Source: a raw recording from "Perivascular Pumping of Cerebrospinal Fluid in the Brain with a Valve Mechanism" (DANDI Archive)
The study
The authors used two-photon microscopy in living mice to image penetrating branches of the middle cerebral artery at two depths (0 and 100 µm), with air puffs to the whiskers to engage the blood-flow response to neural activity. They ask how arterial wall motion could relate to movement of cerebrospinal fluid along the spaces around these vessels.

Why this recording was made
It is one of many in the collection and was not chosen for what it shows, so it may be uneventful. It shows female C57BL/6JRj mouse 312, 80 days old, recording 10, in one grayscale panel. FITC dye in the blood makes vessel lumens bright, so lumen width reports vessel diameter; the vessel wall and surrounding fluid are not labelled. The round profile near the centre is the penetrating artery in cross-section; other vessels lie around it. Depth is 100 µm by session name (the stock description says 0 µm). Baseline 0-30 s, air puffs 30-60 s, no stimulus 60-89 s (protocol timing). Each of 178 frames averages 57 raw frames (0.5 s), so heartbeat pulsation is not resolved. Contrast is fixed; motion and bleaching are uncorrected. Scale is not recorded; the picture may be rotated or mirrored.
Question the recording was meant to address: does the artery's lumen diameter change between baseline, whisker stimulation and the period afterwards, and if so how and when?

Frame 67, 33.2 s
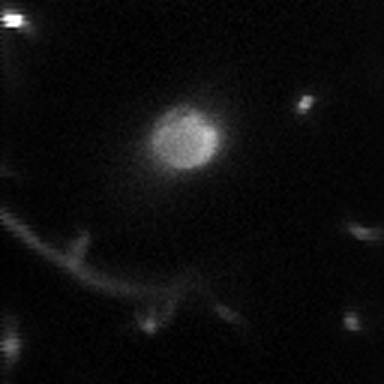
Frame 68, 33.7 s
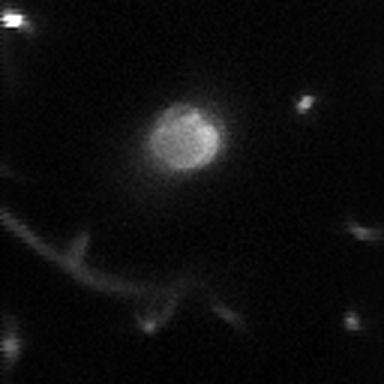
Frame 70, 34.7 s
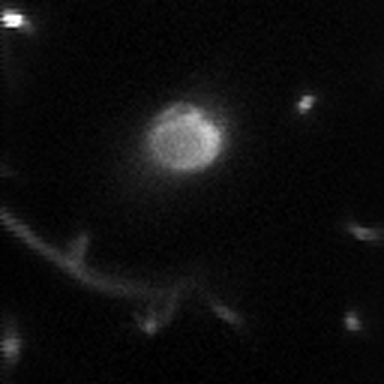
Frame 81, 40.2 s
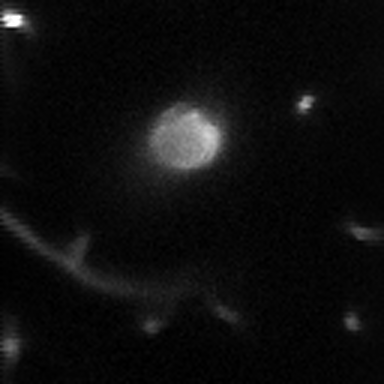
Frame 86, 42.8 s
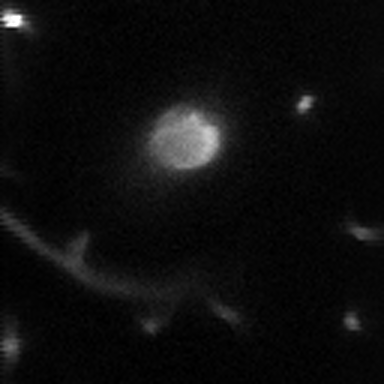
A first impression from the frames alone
The wall moves unevenly around the artery in both dilations. Seen: all flanks move outward at both peaks, but the crescent flank advances by about a fifth to a quarter of its local radius and the opposite flank by about a tenth. The same flank leads in both events and retreats most afterwards. Inference: the wall may be less tethered there, or face a wider fluid space, so perivascular fluid would be displaced mainly on one side. A tilted artery whose section changes as it widens could look the same. Models that assume concentric dilation would be wrong in the first case.

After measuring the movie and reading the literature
Brain artery widens off-centre, cause still unclear
In both widenings of one mouse's brain artery during whisker stimulation, its outline grew more on the upper side than the lower side, which fits even widening plus a small sideways shift of the imaged outline and does not show that one part of the wall is looser.

The tests that would decide the cause, a depth stack and labels for the vessel wall and fluid space, cannot be run on this recording. What follows separates what is seen from what it might mean.

Seen: the artery widened twice during the puff period, near 35 s and 54 s. In 2 of 2 dilations the upper edge advanced far more than the lower: 7-8 px against 1-2 px at half height. The first reader was right that the movement is uneven and repeats. Its size was overstated by a dim crescent crossing the threshold: at a low threshold the upper flank gains 13-15%, the lower flank 9-10% and the lower-left flank 3-5%.

Uniform widening of about 4 px plus a one-sided shift of about 2-2.5 px describes the outline; shape change beyond that is small at low thresholds. After subtracting the motion of distant vessels, the shift is 1.8-2.7 and 2.1-3.1 px, against a baseline maximum of 0.55. A locally mobile wall is therefore not required.

The same mouse's upper plane shows a clear shift in 1 of 2 events, and there the lower edge moved inward. In the other four movies, from other mice, shifts are threshold- or method-dependent in three and unresolved in one. No claim about arteries in general follows.

Untested: why. A simulated straight tilted tube dilating in place stays nearly symmetric, so tilt alone fails; tilt plus a small axial shift succeeds. One-sided haze suggests oblique or bent vessels, and one of six capillaries dims with both dilations, as an axial shift might cause. Against this, the other five capillaries barely change, and haze and motion are not on one line. The link to diameter also weakens once capillary appearance is included, which counts against a purely mechanical, diameter-driven displacement. I favour axial sampling of an oblique artery (about 50%) over true lateral movement (about 35%). Uneven tethering or a one-sided fluid space cannot be judged.

Averaging over 0.5 s could not readily create a seconds-long shift relative to other vessels, but optical sectioning of an oblique vessel could, and the shift is about one native pixel or less.

The nearest work opened, PMC7441569, measures tissue displacement around dilating arterioles and models them symmetrically. PMC6585017 describes eccentric fluid spaces, and PMC7771676 models rigid artery motion. I found no angular profile of evoked dilation. The source paper could not be opened, so what it reports is unknown. What is new here is one artery's off-centre widening, of unknown cause.

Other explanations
1. One flank less tethered or facing a wider fluid space (part of (b)). For: similar direction in 2 of 2 events here and 1 clear event in the other plane. Against: a whole-section shift suffices; wall and fluid space unlabelled; no vessel above the artery to report tissue there. About 20% as a material contributor.
2. Tilt alone, dilating in place, the first reader's rival. Straight-tube simulation (10-40 deg) gives at most 0.12 px difference between sides without axial shift. Below 5%; a curved or branching vessel was not simulated.
3. Threshold or crescent brightness. Inflates the upper flank (26-28% against 13-15%), and the measured shift grows with threshold (1.8 to 2.7, 2.1 to 3.1). But the low-threshold and gradient estimates keep the asymmetry. About 10% as the whole cause.
4. In-plane motion. Common motion is 0.16-0.55 px up depending on estimator, so only a minor part.
5. Noise. Both main events exceed the baseline maximum by more than threefold.

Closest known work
Nearest: PMC7441569 (opened, passages read). Same: two-photon imaging of arteriole dilation, tissue moving 20-80% of the wall displacement; it notes that perivascular spaces can be eccentric and elliptical. Differs: cylindrically symmetric model and, in the passages read, no angular profile or centre shift of the artery. Left as new: a registered angular profile of one artery showing an off-centre outline during dilation, cause unknown.
PMC6585017 (opened): penetrating arteries can sit eccentrically in their fluid space; static geometry.
PMC7771676 (opened): models rigid artery motion added to wall expansion; cardiac pulsation, simulated.
PMC9107702 (opened): poroelastic model that leaves eccentricity out.
PMC9941497 (opened): line-scan diameters, concentric-cylinder model.
PMC6242982 (opened): wall motion from line scans, no angular result seen.
PMC12567072 (opened): valve model; used for the source citation.
PMC10336390 and PMC10351203: seen in searches, not opened.

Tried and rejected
In-plane motion as sole cause. Straight tilted tube dilating in place. Regression of the upward shift on capillary appearance: R2 0.87, against 0.79 for diameter alone; with both, 0.88 and the diameter coefficient drops from 0.55 to 0.16. This goes against a purely diameter-driven shift, but the components also contain in-plane motion. Slow focus drift alone: the lasting capillary change does not track the shift, but the capillary also dims further during the second dilation, so a transient focus change is not rejected. Haze direction as predictor of motion: away by more than about 120 deg in 4 of 6 movies, not in 2; inconclusive. A general claim over mice: rejected by the mixed counts in a check. A check displacements were superseded by checks.
Data handling: averaging 57 raw frames can blur motion within 0.5 s and hides heartbeat, but cannot easily create a seconds-long shift seen relative to distant vessels. Optical sectioning of an oblique vessel (a projection effect) could create it. Enlargement by 3x means that the shift is under or about one native pixel. One excerpt with two events cannot show how general it is.

